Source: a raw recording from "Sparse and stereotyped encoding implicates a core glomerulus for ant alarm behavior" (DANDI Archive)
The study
The authors image odour-evoked calcium responses in the antennal lobe, the first smell centre of the brain, of living clonal raider ants (Ooceraea biroi). They ask how alarm pheromones are represented across glomeruli and how alike this is between individuals. Ants received alarm pheromones, general odorants or paraffin oil (negative control).

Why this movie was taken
It is one of many recordings, from the unilateral alarm pheromone set, and was not chosen for what it shows. A worker aged 98-104 days carries GCaMP6s in olfactory sensory neurons (ObirOrco-QF2, 15xQUAS-GCaMP6s; also ie1-DsRed); their axons end in glomeruli, which brighten as calcium rises. The alarm pheromone 4-methyl-3-heptanol (0.75%) was given from 2.3 to 7.3 s. Two-photon, right lobe; up is lateral, right is anterior, though the picture may be rotated or mirrored. 40 volumes, about 1.2 s apart, 0-47.18 s; 0.385 µm per pixel. Left: fluorescence, maximum projection of 8 planes (35-140 µm deep), dim planes brightened. Right: largest dF/F among planes over the first two volumes, black 0% or less to white +192%; falls are not shown. Sideways shifts were corrected, depth drift and bleaching were not; movement can cause speckle, patches or bright edges. Projection merges depths.

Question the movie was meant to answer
Does fluorescence change in the antennal lobe around the odour period and, if so, where, when and for how long?

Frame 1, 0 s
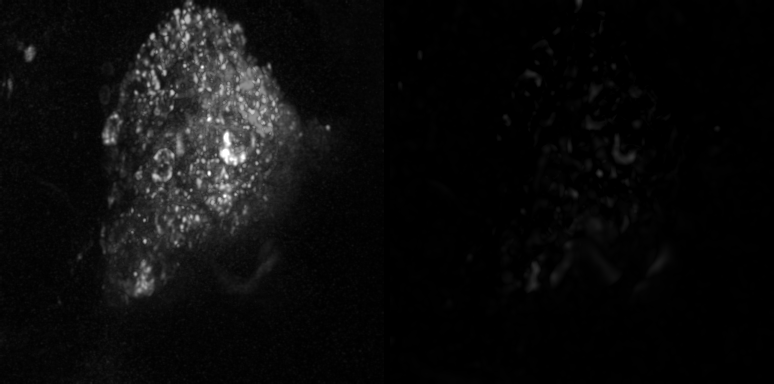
The olfactory sensory neurons are at rest here, about two seconds before the alarm pheromone arrives. Their cell bodies sit in the antenna, outside the picture, and what we see is the antennal lobe, where their axons end. In insects generally, each such neuron expresses mainly one odorant receptor together with the co-receptor Orco, and neurons sharing a receptor converge on the same glomerulus; clonal raider ants have roughly 500 glomeruli. Odour binding opens the receptor-Orco channels, spikes travel down the axons, and calcium entering the terminals brightens GCaMP6s. The signal therefore reports mostly the input to each glomerulus, not the output of projection neurons.

The Orco-positive axons fill the lobe with uneven resting fluorescence, with dense bright puncta, a few ring-like profiles and one very bright cluster near the centre. The puncta may be axonal swellings, or indicator aggregates or autofluorescent granules in this old worker, so brightness alone does not mean activity. The dF/F map is nearly dark, with only thin crescents and specks, which fit slight movement; this volume also helps define the baseline, so little change is expected. The test is whether 4-methyl-3-heptanol activates a few glomeruli or many, and for how long.

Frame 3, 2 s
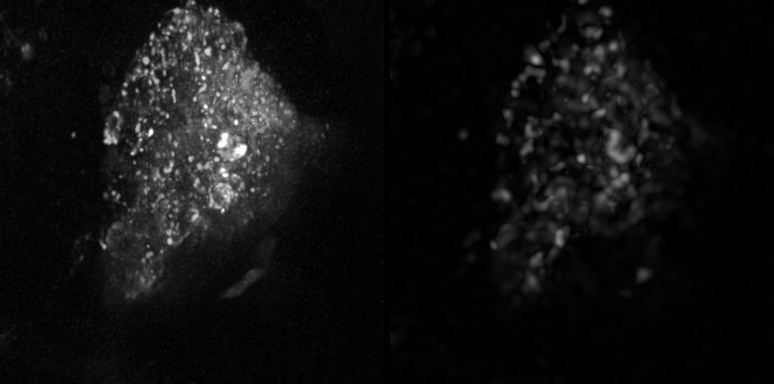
The brain has probably shifted in depth, and no glomerulus shows a convincing calcium response yet. The alarm pheromone valve opens at about the time of this volume, so the odour has had little or no time to reach the antenna, open receptor-Orco channels and load the axon terminals with calcium. Even so, dF/F rises in crescents and blobs across the whole lobe, and also on the strand of tissue outside it. A ring-like profile present in the first two volumes is lost, and the central bright cluster changes shape, as if different tissue has entered the imaging planes.

The strand and another ring-like profile had already changed by 1 s, before odour, so the movement is not simply a reaction to it. Muscle contraction, gut movement or haemolymph pumping could be the cause. The first two volumes set the baseline, so their dark maps understated this motion. A weak early response hidden beneath it cannot be excluded; a real one should persist as a glomerulus-sized patch.

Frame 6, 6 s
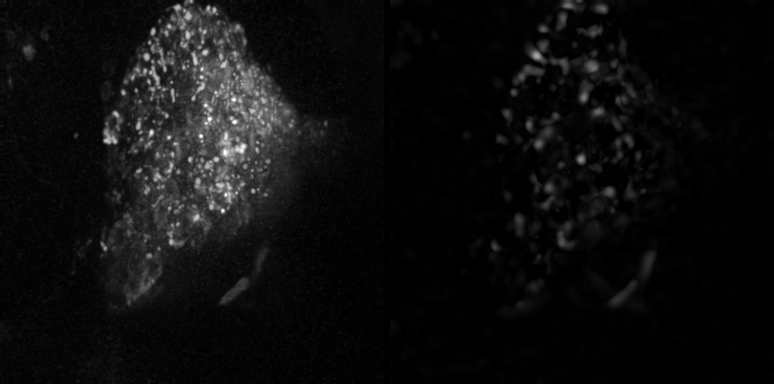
The sensory axons show no sustained odour response that I can separate from movement, although 4-methyl-3-heptanol has been on for several seconds. This is not yet a negative result: in other work with this preparation the first five volumes serve as baseline, because calcium responses are not usually detected before then (PMC11265976). Here dF/F stays broad at 4 s, then thins by 6 s to scattered specks and crescents as the raw structures partly return toward their first arrangement. Toward the posterior side of the lobe (if the stated orientation holds), a rounded patch of plausible glomerular size and a narrower neighbour brighten together at 4 s, but both lose about 40% of their peak by 5 s, so this could be a brief response or tissue passing through the planes. A small central spot persists, but it was already there at 2 s.

The strand outside the lobe alternates between two shapes from volume to volume, while the central cluster breaks into separate puncta by 6 s. This suggests back-and-forth movement on top of a depth shift, probably from muscle or haemolymph pumping. Sparse or weak activation remains possible, and the map would hide any fall in calcium.

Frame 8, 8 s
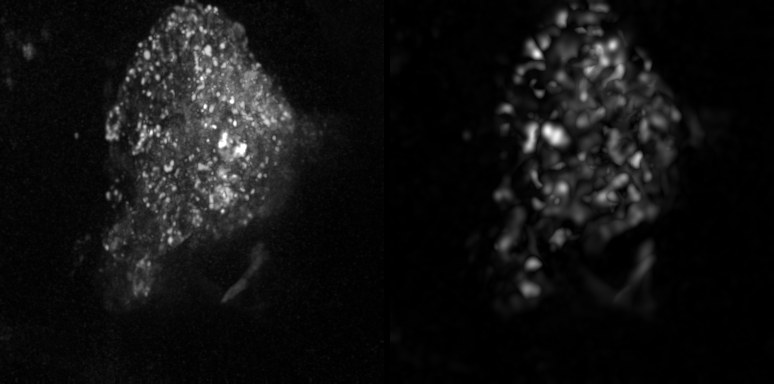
A few sensory terminals may now be taking up calcium, giving the best candidate response so far, though movement is still a strong rival explanation. At 7 s, close to odour offset, two neighbouring patches brighten toward the posterior side of the lobe (if the stated orientation holds), where two weaker ones flickered at 4 s, while most other tissue stays dim. The narrow one lies over streaked raw puncta that, relative to the whole lobe, are over 30% brighter than at 6 s and about 20-25% brighter than at 2-4 s, when the tissue was arranged most like this. Both patches persist at 8 s, and the other becomes rounder and brighter, as expected if axons sharing a receptor fill one glomerulus with calcium. The rise comes almost 5 s after valve opening, but that delay suits this preparation, where baselines are taken over the first five volumes because responses usually appear later (PMC11265976).

By 8 s, however, dF/F rises in blobs and crescents throughout the lobe. The outside strand bends at 7 s and straightens again, and a ring-like profile appears at the lobe's medial end, so the broad rise is probably mostly tissue shifting in depth, and a few spots at the lobe's edge had brightened as much by 7 s. The paired patches should stay in place as that motion reverses if they are neural.

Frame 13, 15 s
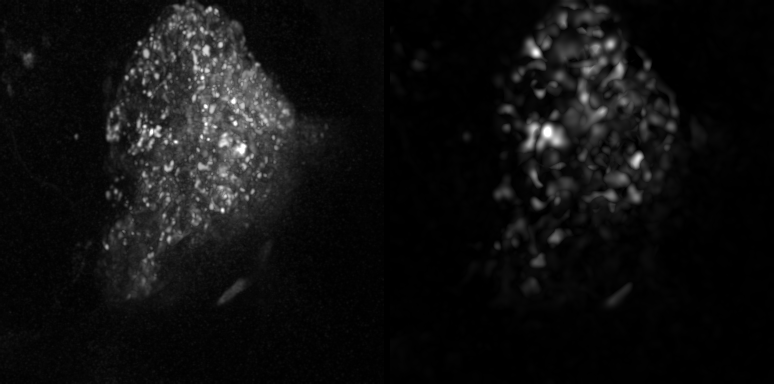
The lobe settles in its shifted position for about five seconds and then moves, probably part of the way back toward an earlier depth. From 8 to 13 s the dF/F pattern is largely fixed. The paired posterior patches stay in place and, after a slight dip at 10 s, brighten to 13 s. An elongated patch medial to the central cluster also builds. By 15 s, within one volume, that patch has lost more than half its signal and dF/F across the lobe has dropped by about a third, the medial ring-like profile is lost and the outside strand shortens. GCaMP6s in terminals would not normally clear that fast across the lobe and change the strand too, so movement explains most of the drop.

The paired patches partly pass the test: both remain, but dimmer and reshaped, with one small bright core. They lie over streaked puncta that also rearrange. Their peak, about 6 s after odour offset, falls inside the window in which other work with this preparation measures peak responses (volumes 9-14; PMC11265976), so its timing fits lingering pheromone or prolonged firing; tissue drifting through the planes remains at least as likely.

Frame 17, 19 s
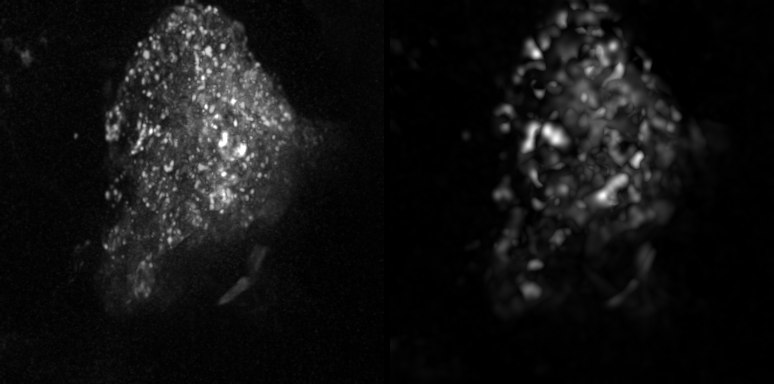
The lobe probably moves back toward the depth it held from 8 to 13 s, and this argues against a calcium origin for one candidate. From 15 to 18 s the pattern inside the lobe is mostly stable, while the outside strand keeps switching shape, so the strand's quick motion is partly independent of the lobe's slower shifts. At 19 s, within one volume, the elongated patch medial to the central cluster returns, a ring-like profile reappears at the lobe's medial end and the central cluster gains a second bright body. Fresh firing could fill terminals this fast, but it would not also bring back the ring, so the patch's earlier build-up was probably tissue drifting into the planes.

The paired posterior patches persist through both positions, reshaping at 19 s, about 12 s after valve closure. GCaMP6s itself fades within a few seconds once firing stops, so a neural signal here would need prolonged firing or lingering odour. That is possible: in another recording of this ant, the central cluster was still brightened more than 20 s after a pulse of a different alarm pheromone. Persistence alone therefore decides nothing, and the reshaping leaves local displacement a strong rival.

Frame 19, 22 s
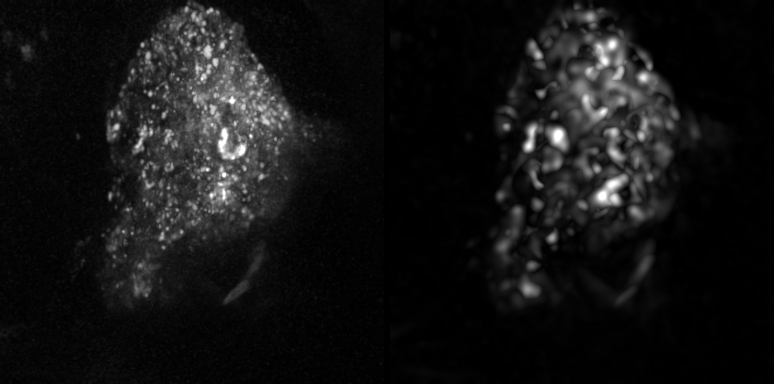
The lobe probably keeps drifting in depth in the direction of its 19 s jump, now about 15 s after the pheromone valve closed, and no new calcium response stands out. The two bright bodies of the central cluster join into a horseshoe over two volumes, as if successive parts of one curved structure enter the planes. The medial ring-like profile loses its clear outline by 22 s, and the outside strand's two pieces merge into one curve. Blobs and crescents strengthen over much of the lobe at the same time, as expected from displaced puncta rather than odour-tuned glomeruli.

The elongated patch medial to the cluster broadens and brightens with this drift, over puncta that rearrange in the raw fluorescence, which further supports a movement origin. Of the paired posterior patches, one becomes rounder and more compact while the other stays narrow. Renewed firing in one glomerulus could do this, but such late reshaping beside moving tissue fits displacement better.

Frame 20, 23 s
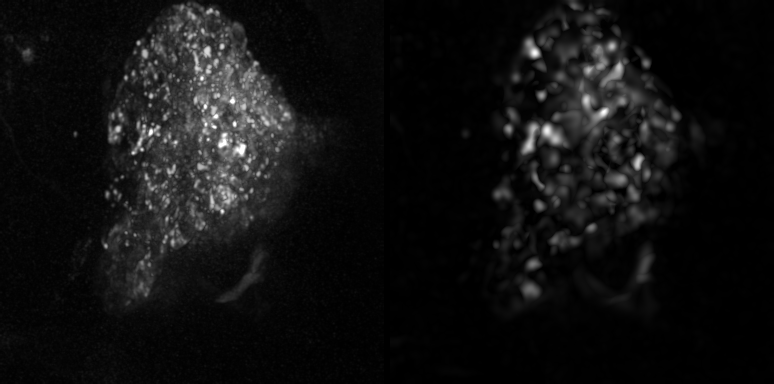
The lobe probably jumps in depth again, about 16 s after the pheromone valve closed, and the sensory terminals show no new response. Within one volume the horseshoe at the centre breaks into separate bright bodies, the outside strand takes on a sharper bend and the elongated patch medial to the cluster is almost completely lost. GCaMP6s usually decays over a second or more, and falling calcium would not also rearrange these structures. This second abrupt loss, like that at 15 s, supports the reading that the patch was tissue passing through the planes.

The paired posterior patches remain, but the one that had just become compact now dims and turns two-lobed, while its narrow neighbour largely keeps its shape. A glomerulus losing calcium should fade in place, so this reshaping further weakens the case for a lasting odour response. A forked patch lateral to the cluster holds its form through the jump, but persistence this late does not tie it to the odour.

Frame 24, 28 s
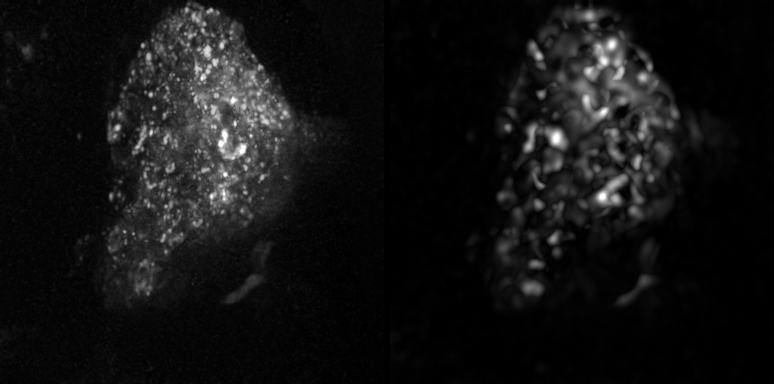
The lobe probably returns toward its 22 s depth and largely stays there, about 21 s after the pheromone valve closed, with no new odour response in the sensory terminals. Over 24 and 25 s the separate bodies of the central cluster rejoin into the horseshoe, and the elongated patch medial to it returns. That patch dims and reshapes at 27 s, when a diffuse band crosses the lobe's nearby margin, and recovers by 28 s as the band goes, so it follows tissue position once more.

The rounder of the paired posterior patches becomes compact and bright again at 24 s, alongside the re-forming horseshoe, then stays so. It had the same shape at 22 s and lost it when the horseshoe broke up. Repeated firing timed to these shifts is unlikely, so displaced tissue probably explains the reshaping, although a slow calcium component underneath cannot be excluded. The outside strand still changes shape nearly every volume, so whatever moves it has not stopped.

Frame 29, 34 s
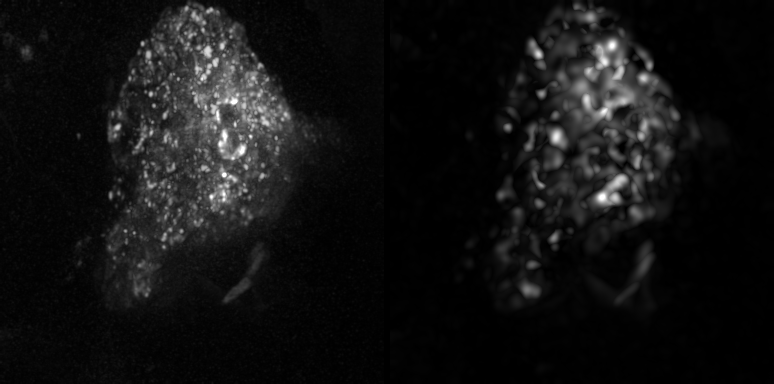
The lobe probably keeps oscillating around its 28 s depth, and the sensory terminals show no new odour response almost 27 s after the pheromone valve closed. The elongated patch medial to the central cluster shortens to a compact blob at 29 s, is still dim at 30 s, then rebuilds and is broad and bright by 34 s. The horseshoe also breaks up briefly at 29 s and re-forms. At 30 s the raw tissue resembles its 13-21 s arrangement, and at 31 s it jumps away again within one volume, so the patch again follows tissue position.

The rounder posterior patch tilts and dims at 30 s, then recovers, while its narrow neighbour is fainter by 34 s: relative to the whole lobe its puncta are about 12% dimmer than at 28 s, although the raw tissue looks much the same. Calcium clearing from one glomerulus could cause that, but so could a small local shift or bleaching of bright puncta.

Lateral to the cluster, the forked patch gains an arched branch by 30 s and largely keeps it. This lies beside a dark gap rimmed by bright puncta that becomes clearer in the raw fluorescence, which favours displaced axonal tissue over late firing. The outside strand still bends and straightens, so movement continues.

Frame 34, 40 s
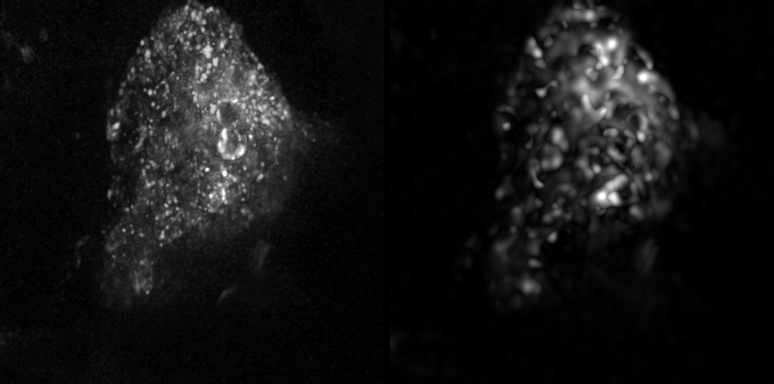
The lobe probably keeps alternating between nearby depths, and the sensory terminals show no separable odour response almost 33 s after the pheromone valve closed. The elongated patch medial to the central cluster brightens to 36 s, fades and thins by 39 s, then recovers within one volume at 40 s. A compact patch at the anterolateral margin follows the same course, nearly vanishing at 39 s. The horseshoe also breaks up at 39 s and re-forms at 40 s, so both patches follow tissue position.

The rounder posterior patch is softer and more elongated at 35, 36 and 40 s, but has a compact core at 38 and 39 s. Its repeated pairing with the horseshoe's shape favours different tissue entering and leaving the planes. At 39 s the lobe revisits its arrangement of 18-21 s. Relative to the whole lobe, the rounder patch is then nearly as bright as at 19 s, but its narrow neighbour is about 30% dimmer. Slow calcium clearing from one glomerulus could do this; so could local drift or bleaching. The outside strand, long at 39 s, almost disappears at 40 s, so the movement has not subsided.

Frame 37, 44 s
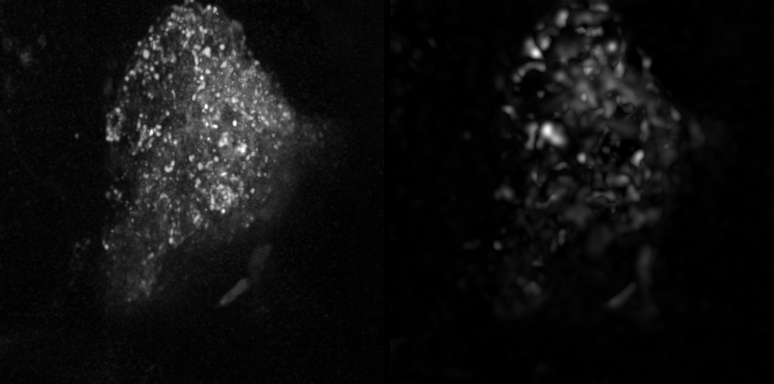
The lobe probably holds its depth until 42 s and then makes the largest jump of the recording within one volume, with no new odour response more than 36 s after the pheromone valve closed. Through 42 s the horseshoe keeps its shape, while the elongated patch medial to it only thins briefly at 41 s. By 44 s the horseshoe has broken into separate puncta, a cluster of puncta appears medial to it, and the elongated and anterolateral patches are gone. GCaMP6s decay would not rearrange tissue this way. Much of the diffuse dF/F rise also collapses, probably because the lobe moves closer to its baseline depth, although the map would hide any falls.

The posterior pair again does the reverse: one patch becomes bright and compact beside its narrow neighbour, over streaked puncta that sharpen in the raw fluorescence. The raw tissue now closely matches its 17 s arrangement, and relative to the whole lobe the rounder patch is as bright as it was then. Odour-driven calcium should have fallen over those 27 s, so this favours tissue entering the planes. The narrow neighbour is nearly 20% dimmer than at 17 s, so a slow calcium component there cannot be excluded.

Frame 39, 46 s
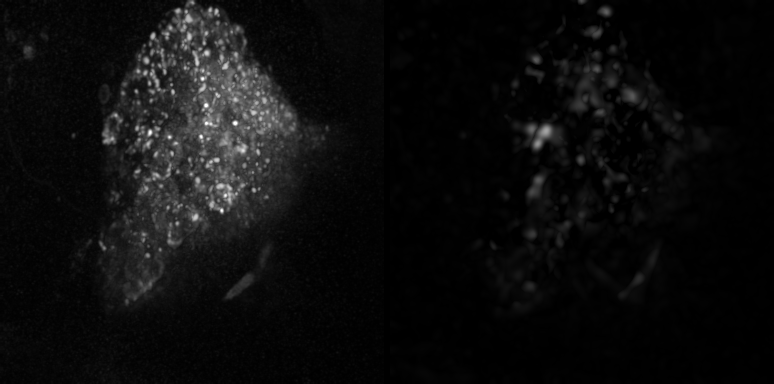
The lobe probably moves closer to its baseline depth, and the recording nears its end without a separable odour response in the sensory terminals. Most of the dF/F rise thins at 45 s and collapses by 46 s, almost 39 s after valve closure. Over the same two volumes the raw puncta rearrange, the lower part of the ring-like profile from the first volumes reappears, and the outside strand joins, then narrows. The central cluster fades to about 10% below its level at 5-7 s, relative to the lobe, although the tissue is arranged much as it was then; a small depth difference, bleaching or a fall in calcium could do this, and the map hides falls.

The paired posterior patches are now the strongest signal left, but they dim and divide into several lobes as the streaked puncta beneath become rounder dots. Relative to the lobe they remain about 10-15% brighter than in the most similar early volumes, at 5-6 s. That could reflect slow calcium or a small lasting displacement; the reshaping favours displacement. A new patch medial to them at 46 s is too late to tie to the odour.

This does not show that these neurons ignore 4-methyl-3-heptanol: movement could mask sparse, brief activation.

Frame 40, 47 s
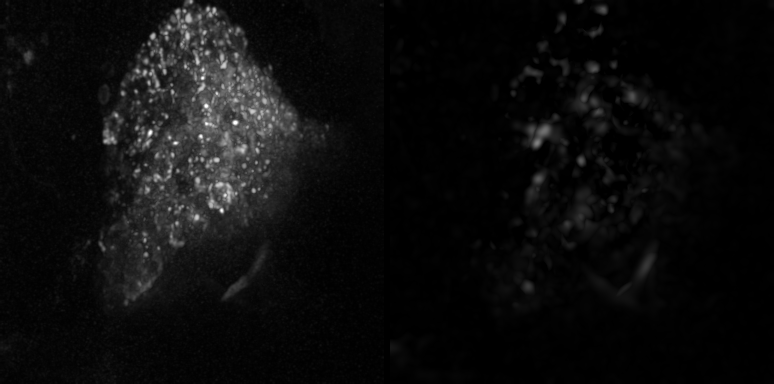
The lobe probably stays near its baseline depth with only small residual movement, and the recording ends without a separable odour response, almost 40 s after the pheromone valve closed. The raw tissue now resembles the first volume as closely as the second volume did, and part of the early ring-like profile is back. The paired posterior patches keep their several-lobed shape and position but dim. Fading in place is what calcium clearing from terminals would look like, so this step alone fits a slow calcium component better than the earlier reshaping did. However, the patch medial to them also shrinks to a compact spot, faint diffuse areas appear deeper in the medial lobe, and the outside strand broadens, so a slight depth change explains it equally well.

Across the movie, the posterior pair remains the only long-lived candidate. It appeared at 7 s, when responses in this preparation can be expected, but it repeatedly changed with tissue position. The sensory neurons may have responded weakly or in few glomeruli; this trial cannot show where, when or for how long.

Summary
Olfactory sensory neurons carry odour signals from the antenna to glomeruli in the antennal lobe, where calcium entering their terminals brightens GCaMP6s. Here tissue movement dominates that signal. At 0-1 s, before odour, dF/F is nearly dark because those volumes set the baseline, but the lobe and the outside strand already move. During 4-methyl-3-heptanol (2.3-7.3 s), dF/F rises in scattered crescents and blobs at 2-4 s, thins by 6 s, then rises again with a pair of posterior patches at 7-8 s. The lobe holds a shifted position until 13 s, moves part of the way back by 15 s, and alternates between positions at 19-42 s, probably different depths. After a large jump at 44 s much of the diffuse rise collapses. At 47 s the raw tissue resembles the first volume as closely as the second volume did, so the lobe has probably nearly regained its baseline depth.

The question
This movie does not give a secure answer. Fluorescence changes, but mostly with tissue position. The best candidate is the posterior pair, especially its narrow member. At 7 s the narrow patch is about 20-25% brighter, relative to the lobe, than at 2-4 s, when the tissue was arranged most similarly. The pair peaks at 13 s. That timing is plausible: related work on this preparation treats volumes 1-5 as pre-response and volumes 9-14 as the peak, and finds only a few of about 500 glomeruli responding to alarm pheromones (PMC11265976). The narrow patch later dims by 20-30% between similarly arranged volumes (17-19 s and 39-44 s), which could be slow clearing of calcium, local drift or bleaching.

Against a response, spots at the lobe's edge brightened as much at 7 s, and the rounder patch was equally bright at 17 and 44 s when the tissue matched. In another recording of the same odour in this ant, with a steadier lobe, neither patch rose clearly at 6-11 s, although both were already bright. The central cluster, which brightened and stayed bright in this ant after 12% 6-methyl-5-hepten-2-one, shows no rise here at 7 s beyond movement. A weak, brief or sparse response, or a fall in calcium, could be hidden. Insensitivity to this pheromone is not shown.

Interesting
1. The outside strand changes shape in most volumes, sometimes while the lobe is stable (15-18 s). It may be muscle, trachea or a nerve moved by muscle or haemolymph pumping. I am confident that it moves, but not of its identity or drive. Faster imaging with muscle or tracheal labels, and heartbeat recording, would test this.

2. The central cluster switches between a horseshoe and separate bodies (22-24, 39-40 s). It is probably the rim of one glomerulus cut at different depths, since it brightens as a unit after another odour in this ant; an axon bundle is possible. I am moderately sure of the depth explanation. A fine z-stack, then antibody staining of the fixed brain, would test it.

3. Dense bright puncta fill the lobe. In this 98-104-day-old worker they could be axonal swellings, indicator aggregates or autofluorescent granules. Their presence is clear, but a link to age is a guess. Young and old workers, with and without GCaMP6s, could be compared, adding spectral imaging and synaptic markers.

